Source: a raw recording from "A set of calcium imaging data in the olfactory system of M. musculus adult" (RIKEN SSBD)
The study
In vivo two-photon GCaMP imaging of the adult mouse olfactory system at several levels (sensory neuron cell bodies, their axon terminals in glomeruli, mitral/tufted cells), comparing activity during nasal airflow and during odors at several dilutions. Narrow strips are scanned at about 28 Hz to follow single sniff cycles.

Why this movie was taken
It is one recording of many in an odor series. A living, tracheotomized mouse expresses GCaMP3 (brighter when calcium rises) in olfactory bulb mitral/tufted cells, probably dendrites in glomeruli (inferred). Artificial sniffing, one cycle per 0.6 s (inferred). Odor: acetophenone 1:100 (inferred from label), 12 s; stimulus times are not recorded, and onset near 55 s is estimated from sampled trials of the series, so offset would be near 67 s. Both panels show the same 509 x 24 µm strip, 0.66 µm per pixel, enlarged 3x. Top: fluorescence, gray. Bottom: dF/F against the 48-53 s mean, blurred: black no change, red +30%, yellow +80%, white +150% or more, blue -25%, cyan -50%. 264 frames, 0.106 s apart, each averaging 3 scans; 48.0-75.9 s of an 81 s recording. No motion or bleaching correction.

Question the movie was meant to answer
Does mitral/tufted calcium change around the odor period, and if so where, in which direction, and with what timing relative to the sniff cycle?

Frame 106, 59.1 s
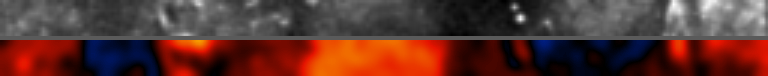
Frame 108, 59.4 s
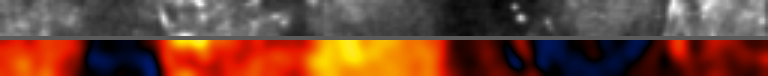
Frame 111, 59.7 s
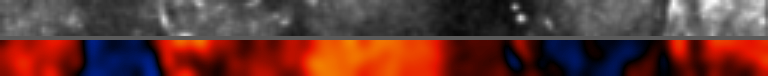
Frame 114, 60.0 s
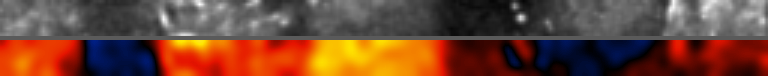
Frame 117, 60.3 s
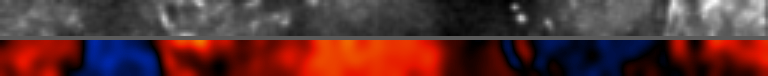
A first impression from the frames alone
A strongly odor-excited glomerulus goes silent for over 8 s, by more than the airflow rhythm it lost. Seen: mitral/tufted signal peaks near 107%, falls below its mean by 59.0 s, and stays 15-18% low with no sniff ripple to the end, while both neighbours regain rhythm. Before odor its ripple was weaker than its neighbours' 5-10%, so removing the visible ripple alone seems too small to explain the drop. Inference: it lost a tonic input or activity that slow GCaMP3 shows as baseline, or it is actively inhibited, or its receptor axons are blocked. The dim near-side unit was excited for 12 s and returns to its mean without undershoot, so calcium clearance after excitation is not enough. The bright state at 48.0 s slightly raises the reference mean.

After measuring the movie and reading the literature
Strong odor switches one glomerulus off for seconds
In one mouse smelling strong acetophenone, one patch of the brain's first smell relay brightened for about 3 seconds, then fell below its resting level, lost its breathing rhythm and stayed flat until each recording excerpt ended about 9 seconds after the odor, in 4 of 4 trials; why it did so was not tested.

The cause was not tested: no axon, glutamate, airflow-off, no-odor or dilution data were available, and the likely source paper could not be read. What follows is one glomerulus-like domain, in one field, over four repeats.

Seen: in 4 of 4 trials acetophenone (from about 55 s) roughly doubles the domain's brightness; it fades over about 3 s although odor continues, crosses its mean at 58.4-59.4 s and ends 16-21% low. Sniff ripple falls from 0.022-0.030 to 0.000-0.004 after odor, and fluctuations shrink about 4- to 8-fold. It is still low at 75.9 s, where the excerpt ends. Two trials have no lateral shift, image structure is preserved and the near side recovers, so motion or focus is unlikely. Averaging and blur cannot make a lasting drop in one domain, but leaked light does account for most of its small in-odor ripple.

My first leak correction was circular. With an independent gain from ripple (0.09-0.12), the level does not step at odor offset in 3 of 4 trials and falls slightly (-0.022) in trial 11. It does not rise, as it might if neighbours were holding it down, though a floor can hide change. In trial 13 the floor takes several seconds to form.

Is the drop larger than the rhythm lost? Drop over pre-odor ripple is 6.7-9.1 here, against 1.6-2.7 in the near unit and 1.8-3.9 in the dim unit, in all four trials. So the reader's inequality holds for this glomerulus, with the caution that its pre-odor ripple is only modestly above noise in two trials. The reader's control unit had almost no rhythm to lose. The near unit, which had, undershoots and recovers with its rhythm. Against a simple link, the late unit loses about half its ripple in all four trials with almost no drop.

Inferred: the simplest account is that a sensitive receptor type is driven so hard that its sensory neurons adapt or stop firing, removing odor, airflow and spontaneous drive together. Spontaneous or poorly sniff-locked drive gives a mean with little ripple, so the excess does not require inhibition; lasting inhibition remains possible at about 25%.

The nearest paper opened, PMC8059884, already describes excitation then suppression below baseline in glutamate input to mitral/tufted dendrites, with matching calcium; PMC4585128 describes minutes-long depression after 30 s of odor. What may be left is the rhythm-free floor outlasting a 12 s odor by at least 9 s while the near neighbour recovers. I read passages, not whole papers. This is a clean, repeatable example of a known kind.

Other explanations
1. Active lasting inhibition (intra- or interglomerular, or presynaptic GABA-B/D2), about 25%. For: strong excitation recruits inhibition; the late unit's partial ripple loss without a drop shows that ripple loss alone does not set baseline. Against: persists about 9 s after odor, no rise at 67 s; a floor can hide change, so not excluded.
2. M/T intrinsic after-effect, about 10%. For: follows the strongest response. Against: 17 s is long; depolarisation block should leave calcium high (inference).
3. Motion, focus, bleaching, display, about 2%. Against: 4/4 trials, two with no lateral shift, structure preserved, flanks recover. A small focus change is not measured directly.
4. Bright state at 48 s raising the reference: rejected as main cause; the floor lies far below the lowest 10% of pre-odor frames.
5. Loss of airflow drive in simple proportion to ripple: at the near or dim unit's ratios (1.6-3.9) it predicts about -0.02 to -0.12 against -0.16 to -0.22 seen, so insufficient alone unless airflow drive is weakly phase-locked or largely tonic here. (Remaining about 3% unspecified; rival 5 merges into the main account.)

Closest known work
Nearest: PMC8059884 (opened, search-word passages). Same: M/T dendrites, adaptation greater at high concentration, 3.5% of glomerulus-odor pairs (26/748) biphasic in glutamate signal, suppression below baseline with reduced glutamate, explained by OSN adaptation, receptor inhibition or lost tufted drive. Differs: odor 2-4 s, not 12 s. Left as new: a rhythm-free floor outlasting a 12 s odor by about 9 s while the near neighbour regains airflow rhythm; not found in the passages read.

PMC4585128 (opened, passages): GCaMP2, 30 s odor depresses later responses for minutes, attributed in its title to reduced peripheral input. Differs: tests later odor pulses; resting level and airflow rhythm not in the passages read.

PMC11908152 (opened, passages): non-monotonic M/T concentration responses, more in sensitive glomeruli, attributed to inhibition. Differs: amplitude against concentration.

PMC7335155 (opened, passages): OSN mixture antagonism; inhibitory responses more easily detected in glomeruli than in OSN cell bodies. Differs: sensory neurons, mixtures.

PMC3610170 (opened, passages): anesthetized/awake M/T imaging; nothing matching in passages read.

Not opened, seen only as citations: Lecoq 2009, Patterson 2013, Inagaki 2020.

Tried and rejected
- Stage shift as cause: trials 11 and 15 have zero median shift and the same drop.
- My first leak test was circular and is withdrawn; the independent one supports no step at 67 s in 3/4 trials, not 4/4.
- In-odor domain ripple as its own response: phase and gain match the late unit, but leak-like gains elsewhere vary (dim 0.05-0.09, dots 0.04-0.11), so a small real response is not excluded.
- General law 'ripple loss gives undershoot': fails for the late unit, 4/4.
- First color decoding clipped above +0.8; peaks are from a check, negative values unaffected.
- Full recovery between trials: pre-odor gray level is similar (0.191-0.209), but display contrast may differ, and the gap was not seen.
- Link between the domain's fall and the late unit's rise: timing varies too little over four trials to test.

